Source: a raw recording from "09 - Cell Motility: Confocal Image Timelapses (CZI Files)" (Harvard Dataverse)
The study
Live cells in hydrogels (3D culture inferred) were imaged hourly to track motility. Three conditions, Control, Stiff and CondMed (inferred: untreated, gel stiffening, conditioned medium), each had three gels and three fields per gel, in four sessions on 17-20 May 2023. Species, cell type and gel composition are not stated.

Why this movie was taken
It is one routine recording of the set, CondMed gel 1, field 2, last session. Left (grey): constitutive red reporter used for cell tracking, maximum projection of 27 planes (nominal step 5.67 µm). Right: the same signal in red over brightfield, middle plane only, used to track gel drift. Both panels show one 639 µm field (10x/0.30; 1.07 µm/pixel). Ten frames, 1 h apart, labelled hours 65-74 (file clocks suggest up to 1 h earlier); hour 0, treatment timing and dose are unknown. Drift in xy and focus is uncorrected: motion shared by the whole field is gel or stage drift, and cells can change brightness by entering or leaving the imaged depth. The projection hides depth; bright parts saturate. Lack of red does not prove lack of reporter. Large round outlines are unidentified.

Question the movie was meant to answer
Do individual cells move or change shape over these 9 h, relative to any drift of the gel, and if so how?

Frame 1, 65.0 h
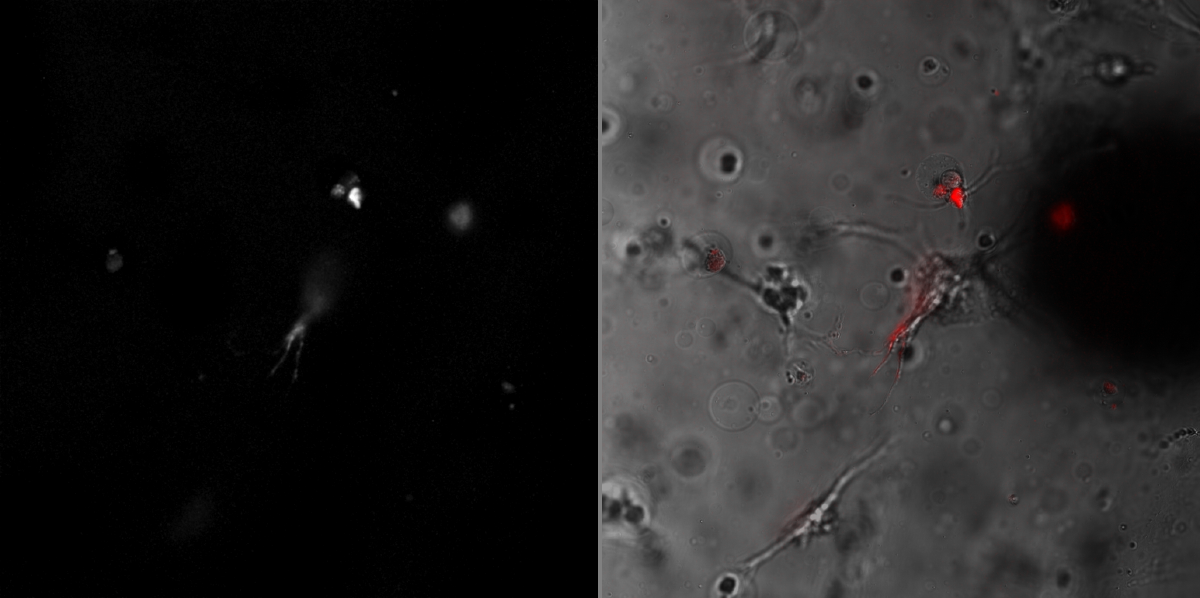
The system is a sparse population of cells living inside a hydrogel, some carrying a constitutive red reporter that marks them for tracking without reporting on their activity. In 3D gels generally, a cell moves by pushing out actin-driven protrusions, gripping the matrix through adhesions, pulling with actomyosin, and either squeezing through the mesh or degrading it. The experiment asks whether cells given conditioned medium, which may carry secreted growth factors or proteases, advance or reshape beyond any drift of the gel.

At 65 h the cells are in mixed states. The central cell, or possibly a group of overlapping cells, is spread and polarised: its broad, granular body tapers into a stalk that splits into several thin, reporter-filled branches, so it has already found enough grip and space to extend. A weakly labelled spindle cell stretches along one axis, and its lower process already forks beside a round, dark-centred body. Other cells with little visible reporter also bear long processes. The brightest cells look compact and clustered at the edge of a large round outline; they could be confined, poorly adherent or dying, but a branched process without visible reporter leaves the same spot, so one of them may be spread. The opaque mass beside the central cell is unidentified, though processes seem to run toward it. One frame shows shape, not whether these branches are advancing, holding or retracting.

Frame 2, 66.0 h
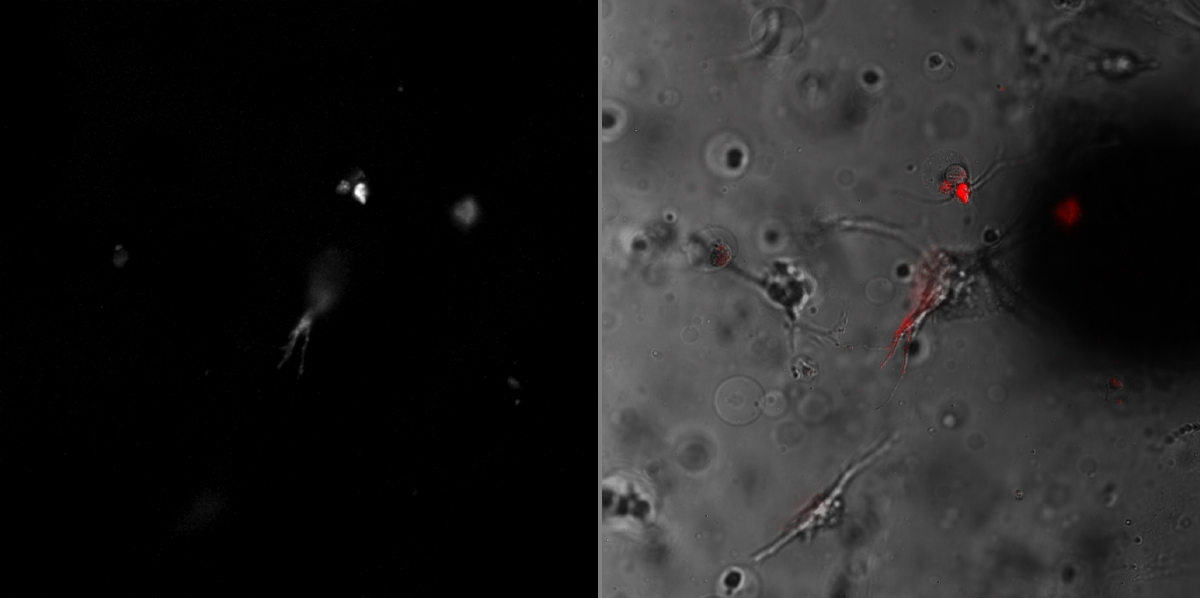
Over this hour the cells mostly hold their positions; nearly all the displacement belongs to the gel. The central branched cell, the compact bright cells and the unlabelled round outlines all shift together by roughly 8 µm, so this is drift rather than migration. Allowing for it, the central cell keeps the same forked process, and the finest extension beyond its branches ends in almost the same place. The brightest reporter-filled tips may be a few micrometres shorter, but that is close to the measurement limit, and a slight focus change could produce it.

The thin thread running from the central cell toward the branched process of its dark, granular neighbour also persists, though whether the two cells touch is unclear. Such stability would fit processes anchored in the matrix, with protrusion and contraction nearly balanced. The spindle cell keeps its axis, but the faint fork at the end of its lower process, beside the round, dark-centred body, can hardly be seen now. It may have drawn back, but a faint, thin structure like this is more easily lost by a small focus change. The granules or small blebs on its flank look rearranged, possibly for the same reason.

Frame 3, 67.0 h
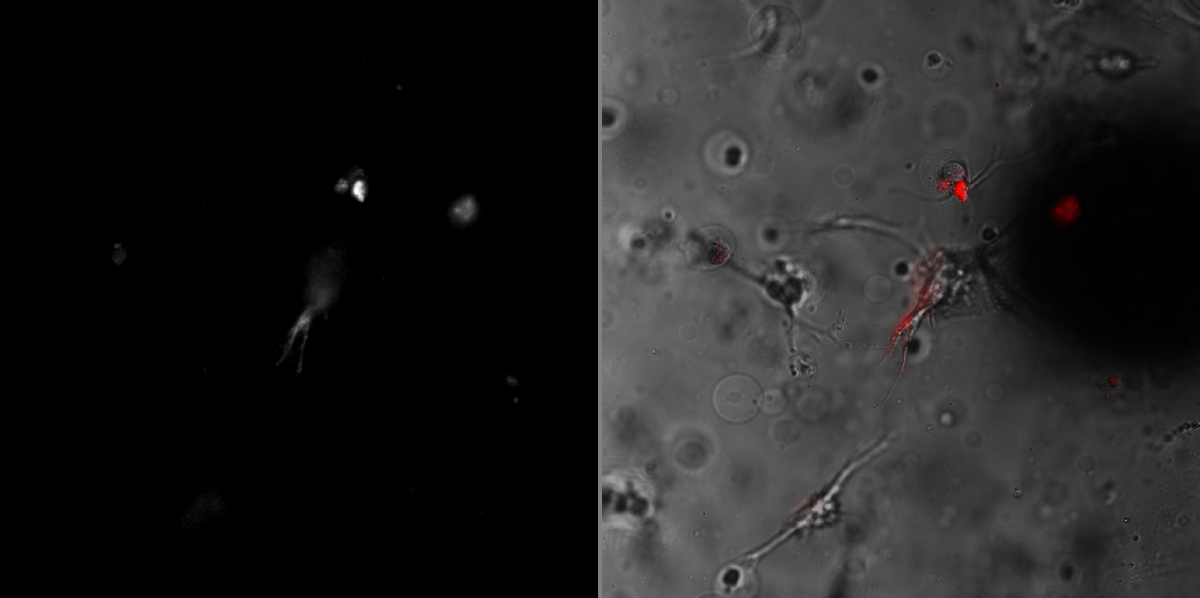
The cells hold their places again, with only about 3 µm of shared drift. The spindle cell's lower process seems to reach farther, because its faint fork beside the round, dark-centred body is visible again. That fork stood in the same place at 65 h and was hardly visible at 66 h, so refocusing of an existing process explains it better than an advance, although a brief retraction and regrowth cannot be ruled out. The granular cell body does not follow: after drift it moves by less than about 1 µm, and the opposite process also stays put. In mesenchymal migration the body should eventually be pulled after a new, gripping front, so nothing here shows such a step.

The weak reporter patch overlaps the upper side of the spindle's body but is too diffuse to assign to this cell or to another at a different depth.

The central cell keeps its forked tips and finest thread in place after drift, which weakens the earlier hint of shortening. Its long upper arm looks slightly longer, possibly through focus.

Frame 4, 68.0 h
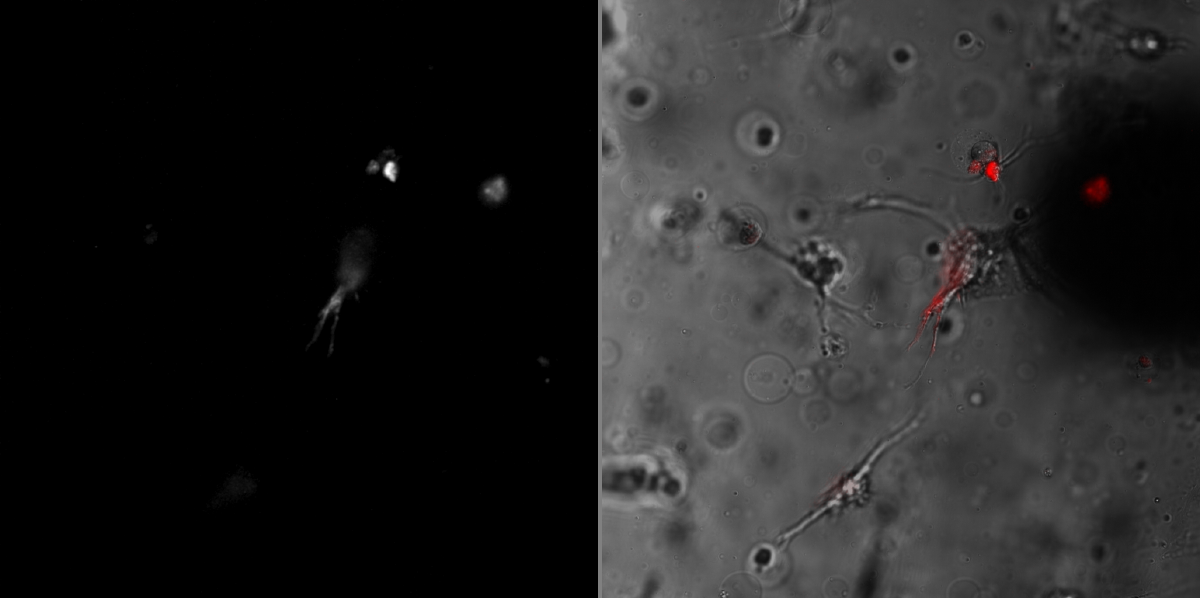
The cells have mostly held still inside the matrix this hour, despite the largest displacement so far: bright compact cells, round outlines and branched cells all shift together by about 39 µm. That common motion is gel or stage drift, not migration.

The spindle cell also holds. After drift is removed, both its tips stay in place, its lower process still forks beside the round, dark-centred body, and its cell body moves no more than a micrometre or two. The fork is somewhat clearer than an hour ago without reaching farther, so it looks like a standing structure coming into focus. A held process would fit adhesions gripping the matrix against steady contractile pull, but adhesions are not visible here. The weak reporter patch keeps its place beside this body, so it still cannot be assigned.

The central cell keeps its fork, fine thread and upper arm, so last hour's hint of arm lengthening gains no support. The small reporter-positive cell near its granular neighbour, already weaker each hour since 65 h, dims again, perhaps by leaving the imaged depth.

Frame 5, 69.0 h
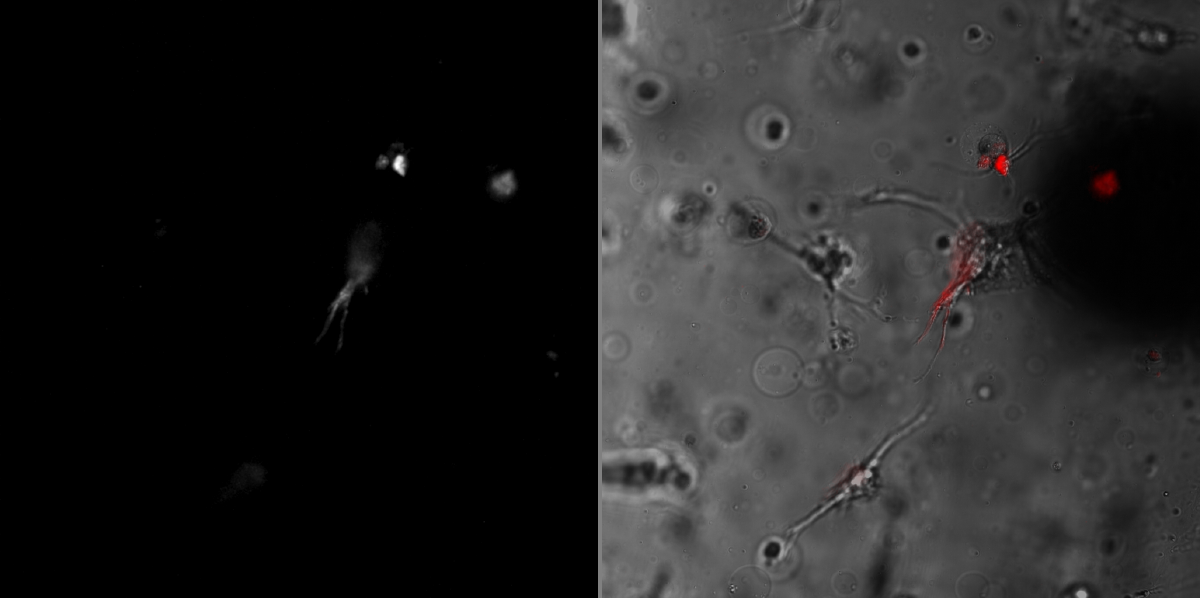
The cells remain in place: gel or stage drift of about 12 µm carries the cells and round outlines together, with little left over. The spindle cell's body and upper process hold, but its lower process can now be followed roughly 10 µm farther, along the flank of the round, dark-centred body instead of stopping at its edge. This could be a real extension, with actin pushing a thin tip along a surface. However, the spindle cell is slowly sharpening in brightfield, so a part that was out of focus may simply have come into view. Its granules and the short, fine projections on its flank look rearranged, which would fit organelle traffic and local membrane activity but could also come from refocusing. The weak reporter patch again moves roughly with this body, so it probably lies in the same region of gel, without proving shared identity.

The granular neighbour's branches and satellite body stay put, while its granules are slightly less sharp. The central cell's fork and thread also persist, which would fit stable matrix anchorage. The small reporter-positive cell dims again without changing outline much, so depth or true signal loss remains unresolved.

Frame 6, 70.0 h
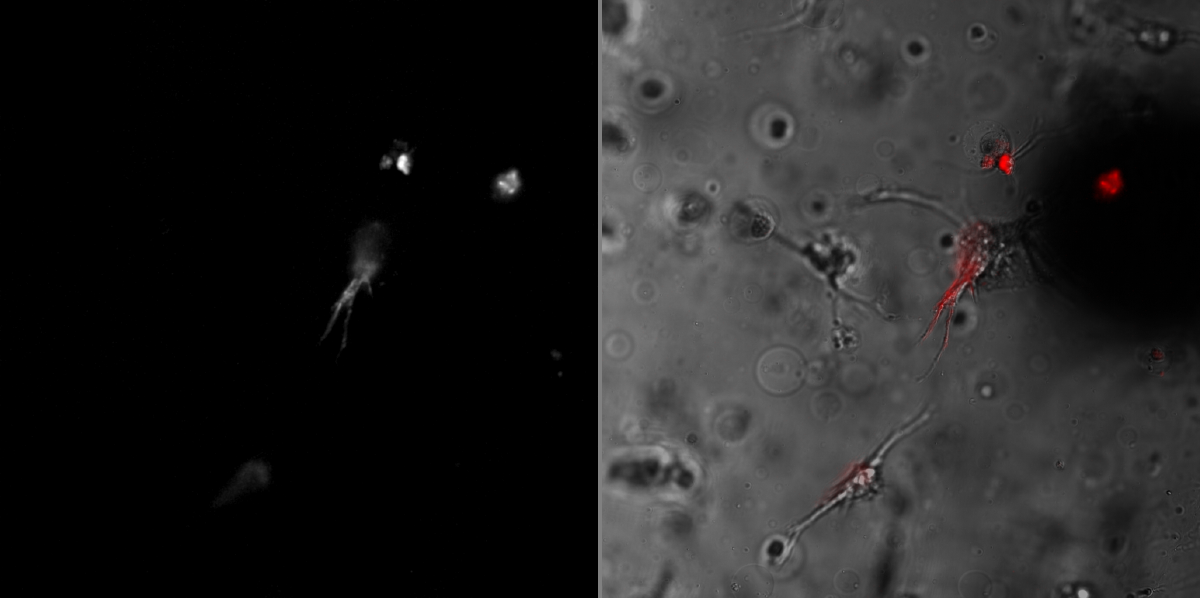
The cells again hold their places, and what changes is mainly which depth is being imaged. Cells and round outlines share a drift of only about 4 µm. The spindle cell's upper process and body stay put, while its lower process is traced several micrometres farther along the flank of the round, dark-centred body. Over two hours the visible gain is nearly 20 µm; slow extension is possible, but the process is also coming into sharper focus. The central cell keeps its fork, which would still fit anchored processes.

The labelled cell overlying the opaque mass now resolves into bright internal patches, while the central cell and the weak reporter patch brighten too. Such a shared change fits axial drift better than simultaneous reporter induction. Meanwhile, the small reporter-positive cell beside the granular neighbour fades out of the projection, yet its round body remains in brightfield. Opposite changes would be expected if the stack slid through the gel, favouring depth over reporter loss, without proving it.

The weak patch now shows a tapered tail parallel to the spindle cell's lower process, about 10 µm to one side, while its head overlaps the spindle's body. It may be part of the spindle cell lying at another depth, or a closely aligned neighbour.

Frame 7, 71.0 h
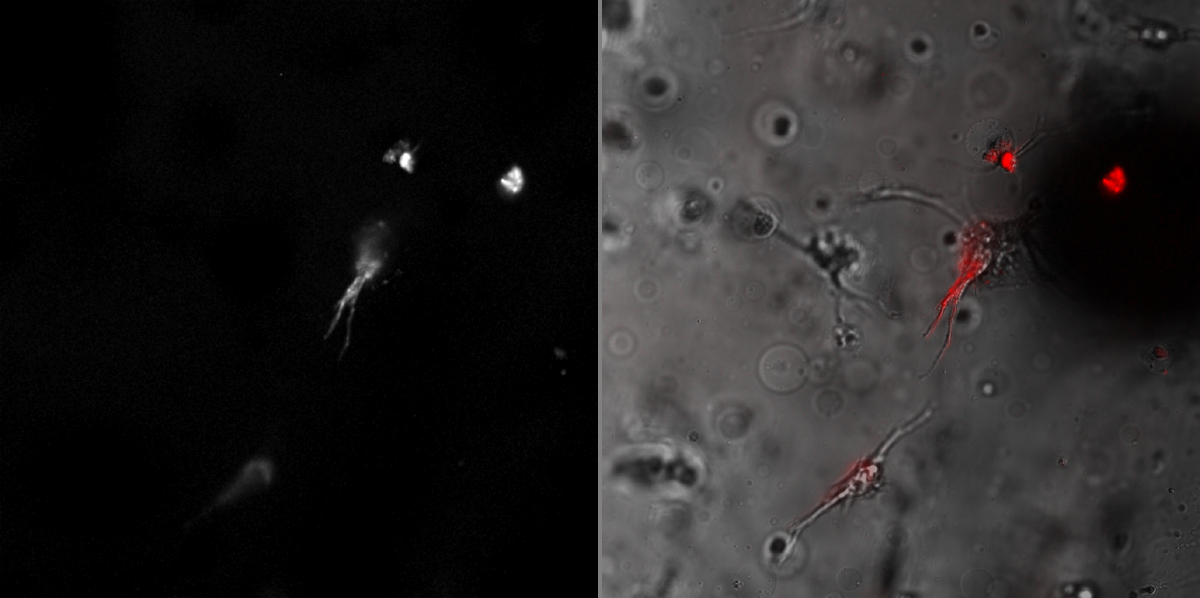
The cells still keep their anchored shapes, and the main change is again in how much of each cell the stack captures. Cells and round outlines share a drift of only about 4 µm. After removing it, the spindle cell's two ends stay where they were an hour ago, including the lower one lying along the round, dark-centred body, and the central cell's long fork neither advances nor retracts. A short side spur on its stalk has faded, either through local retraction or loss of focus.

The weak reporter patch shows the clearest change. Its tail can now be followed roughly 35-40 µm farther, almost to the round body, and its head has a curved, brighter rim. The tail runs parallel to the spindle cell's lower process and only about 7-9 µm to one side, close enough to belong to the same cell or to a tightly aligned partner. The central and compact cells also brighten, and the granular neighbour blurs in brightfield, so the tail was probably revealed by refocusing rather than grown within the hour. A faint haze also appears across the gel, and control gels recorded in the same session show it too, so part of the brightening is not cell-specific.

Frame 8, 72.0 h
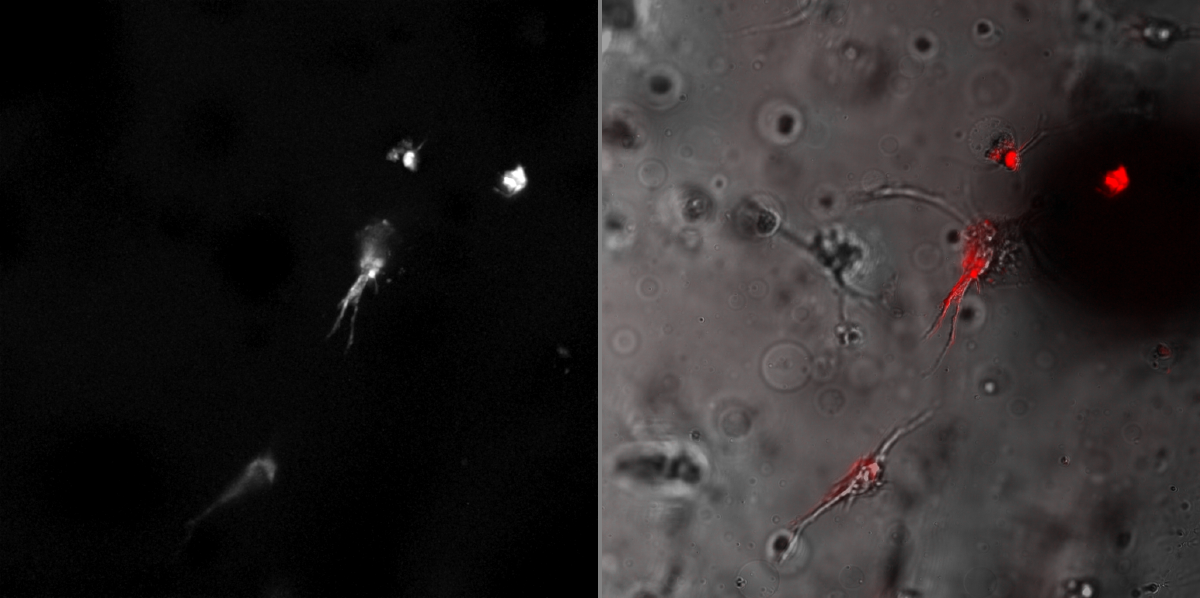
The cells remain anchored, and most of the extra detail is probably an optical gain rather than new growth. After removing about 3-4 µm of shared drift, the spindle cell's ends hold for a second hour, the lower one still lying along the round, dark-centred body. The central cell keeps its fork, and a short spur is again visible on its stalk, so its fading at 71 h was more likely loss of focus than retraction.

The weak reporter signal beside the spindle cell shows a sharper head rim and a stronger tail, about 7 µm from the spindle's process. A very faint continuation now bends from the tail's end and runs some 15-20 µm alongside the round body, where the spindle's lower process was already visible in brightfield. Reporter appearing along a process that was already there points to better detection, and makes the spindle cell a likely source.

The labelled cell over the opaque mass is the possible exception: a thin, curved projection now reaches about 10 µm beyond its body. This could be a new actin-based protrusion, but refocusing may have exposed an existing one.

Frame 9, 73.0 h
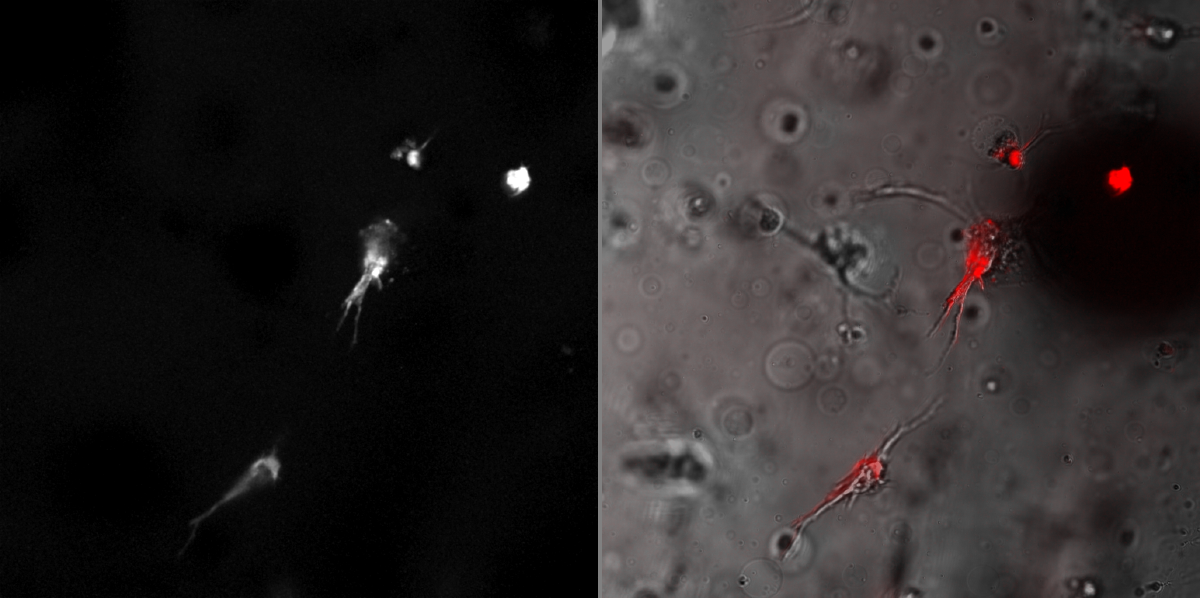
The cells stay in place after about 4 µm of shared drift, and the weak reporter signal now looks more likely to belong to the spindle cell. Its tail stands out clearly past the bend and can be followed about 20-25 µm farther, to the point beside the round, dark-centred body where the spindle's lower process has ended in brightfield since 70 h, and a faint spike follows the upper process. Reporter was therefore probably revealed in an existing process, not pushed there this hour, though two closely aligned cells remain possible.

The brightest compact cell shows a similar change: reporter now runs about 20 µm into the branched process that brightfield has shown at this spot from the start. The compact cell therefore probably has an extended arm of its own.

The labelled cell over the opaque mass no longer shows its long curved projection, only short spikes; it may have retracted or left focus. On the central cell, one reporter-filled branch ends about 10 µm short, but its brightfield extension persists, arguing against true retraction. The granular neighbour's smooth, rounded margin, faintly visible in earlier hours, is clearer while its granules blur, so it is probably a membrane sheet or outline at another depth rather than a new bleb.

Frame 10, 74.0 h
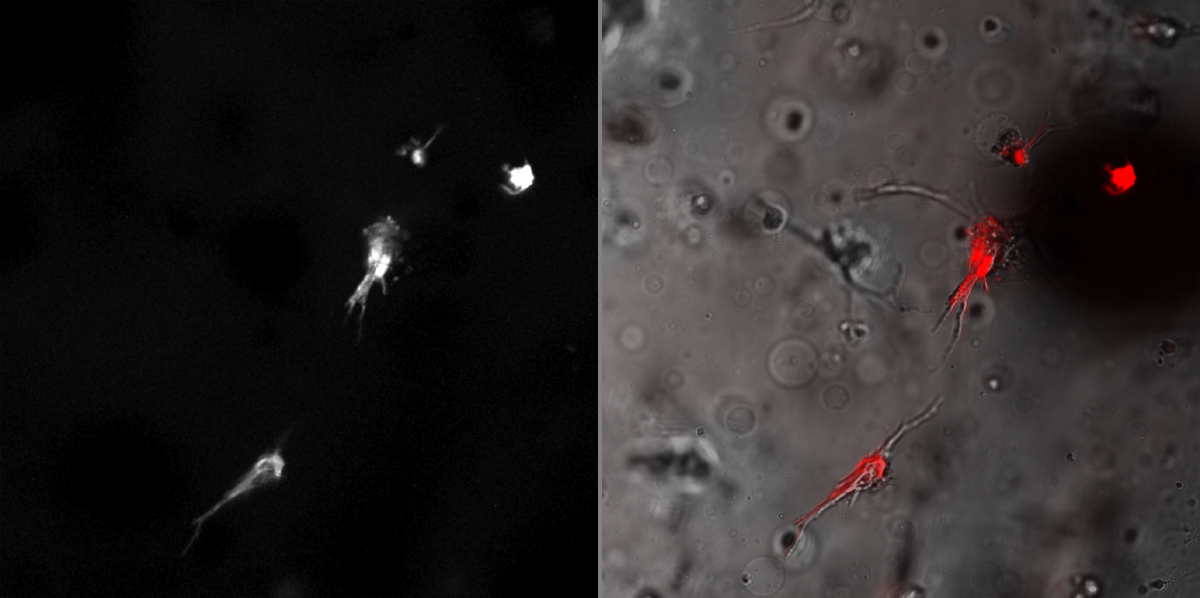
The cells end the recording anchored: after about 4 µm of shared drift, none clearly changes position. Reporter now follows the spindle cell's upper process farther as a faint spike, while its tail still runs along the round, dark-centred body. Reporter along both arms further favours the spindle cell as its source, although an aligned partner is still possible. The compact bright cell now shows reporter along roughly 30 µm of its branched process even as its body dims, so it looks like a spread, anchored cell rather than a simply rounded one.

The labelled cell over the opaque mass again shows a curved projection hugging its lower edge, so its apparent loss at 73 h more likely reflected focus than retraction, though rapid regrowth is possible. The central cell's body and spur brighten while one branch tip dims and its brightfield extension remains, which also suggests a depth change. The granular neighbour keeps its rounded margin, making a short-lived bleb less likely.

Overall, these cells show little net migration over nine hours. The one candidate for growth is the spindle's lower process, which gained nearly 20 µm of visible length from 68 to 70 h, partly or wholly through focus. Stable adhesions or a confining matrix could explain the stillness; one field cannot show what conditioned medium did.

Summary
Cells in this gel hold extended shapes, probably through a balance of actin protrusion, adhesion and contractility against the matrix; in other synthetic gels, fibroblasts carry adhesion protein at their protrusion tips (PMC3857815). From 65 to 74 h the branched central cell, its granular neighbour, the spindle cell and the compact bright cells keep nearly the same spacing, while shared drift carries them nearly 80 µm, roughly half of it at 67-68 h. Other fields of this gel jump 30-33 µm in that same hour, as expected for gel or stage movement. The spindle cell makes no step at 67 h. Its lower process can be traced nearly 20 µm farther along a round, dark-centred body between 68 and 70 h, then holds; growth and refocusing both remain possible.

The imaged depth slides throughout: the spindle cell sharpens steadily while the granular neighbour blurs and the small labelled cell beside it fades out by 70 h. From 70 h the central cell, the spindle and the labelled cell over the opaque mass brighten. Axial drift explains these opposite changes better than altered expression. From 71 h a haze and modest brightening also appear in control gels, so part of the gain is common to the session. By 74 h reporter follows both spindle arms, so it probably belongs to that cell.

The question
The movie answers the question partly. No tracked cell clearly migrates relative to the gel. The spindle body shifts about 7 µm in nine hours, but nearby specks of gel at similar focus shift 4-5 µm the same way, so only a few micrometres could be its own. Its upper end may have drawn in by 5-10 µm.

Shape is less certain. The central cell's fork and upper arm persist, while apparent gains and losses of spurs, tails and curved projections coincide with changing focus. The spindle's lower process is the best candidate for real extension. Small protrusions could be real, but projection and axial drift hide them. Hourly sampling could also miss brief extensions. Cells in two control fields from the same session also mostly hold their places, so stillness here need not be an effect of conditioned medium.

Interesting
First, the compact bright cell is probably not simply rounded or dying. Reporter can be followed progressively farther, to about 30 µm at 74 h, into a branched process already visible in brightfield at 65 h. It may be a viable, anchored cell, or an overlapping neighbour; moderate confidence. A viability dye, membrane label and high-resolution stacks would separate these.

Second, the spindle cell's process stays beside the round, dark-centred body and comes to lie along its flank, and the granular neighbour's branches reach round bodies too. These could be contacts, engulfment or chance overlap; the lasting association is fairly sure, contact is not. Nuclear, membrane and adhesion labels in 3D, then laser cutting, would test contact and tension.

Third, granules seem to rearrange in the spindle and granular cells without clear migration, which could mean organelle traffic in stationary cells; confidence is low because focus shifts steadily through both. Lysosome or lipid dyes, minute-scale imaging and microtubule disruption would test this.

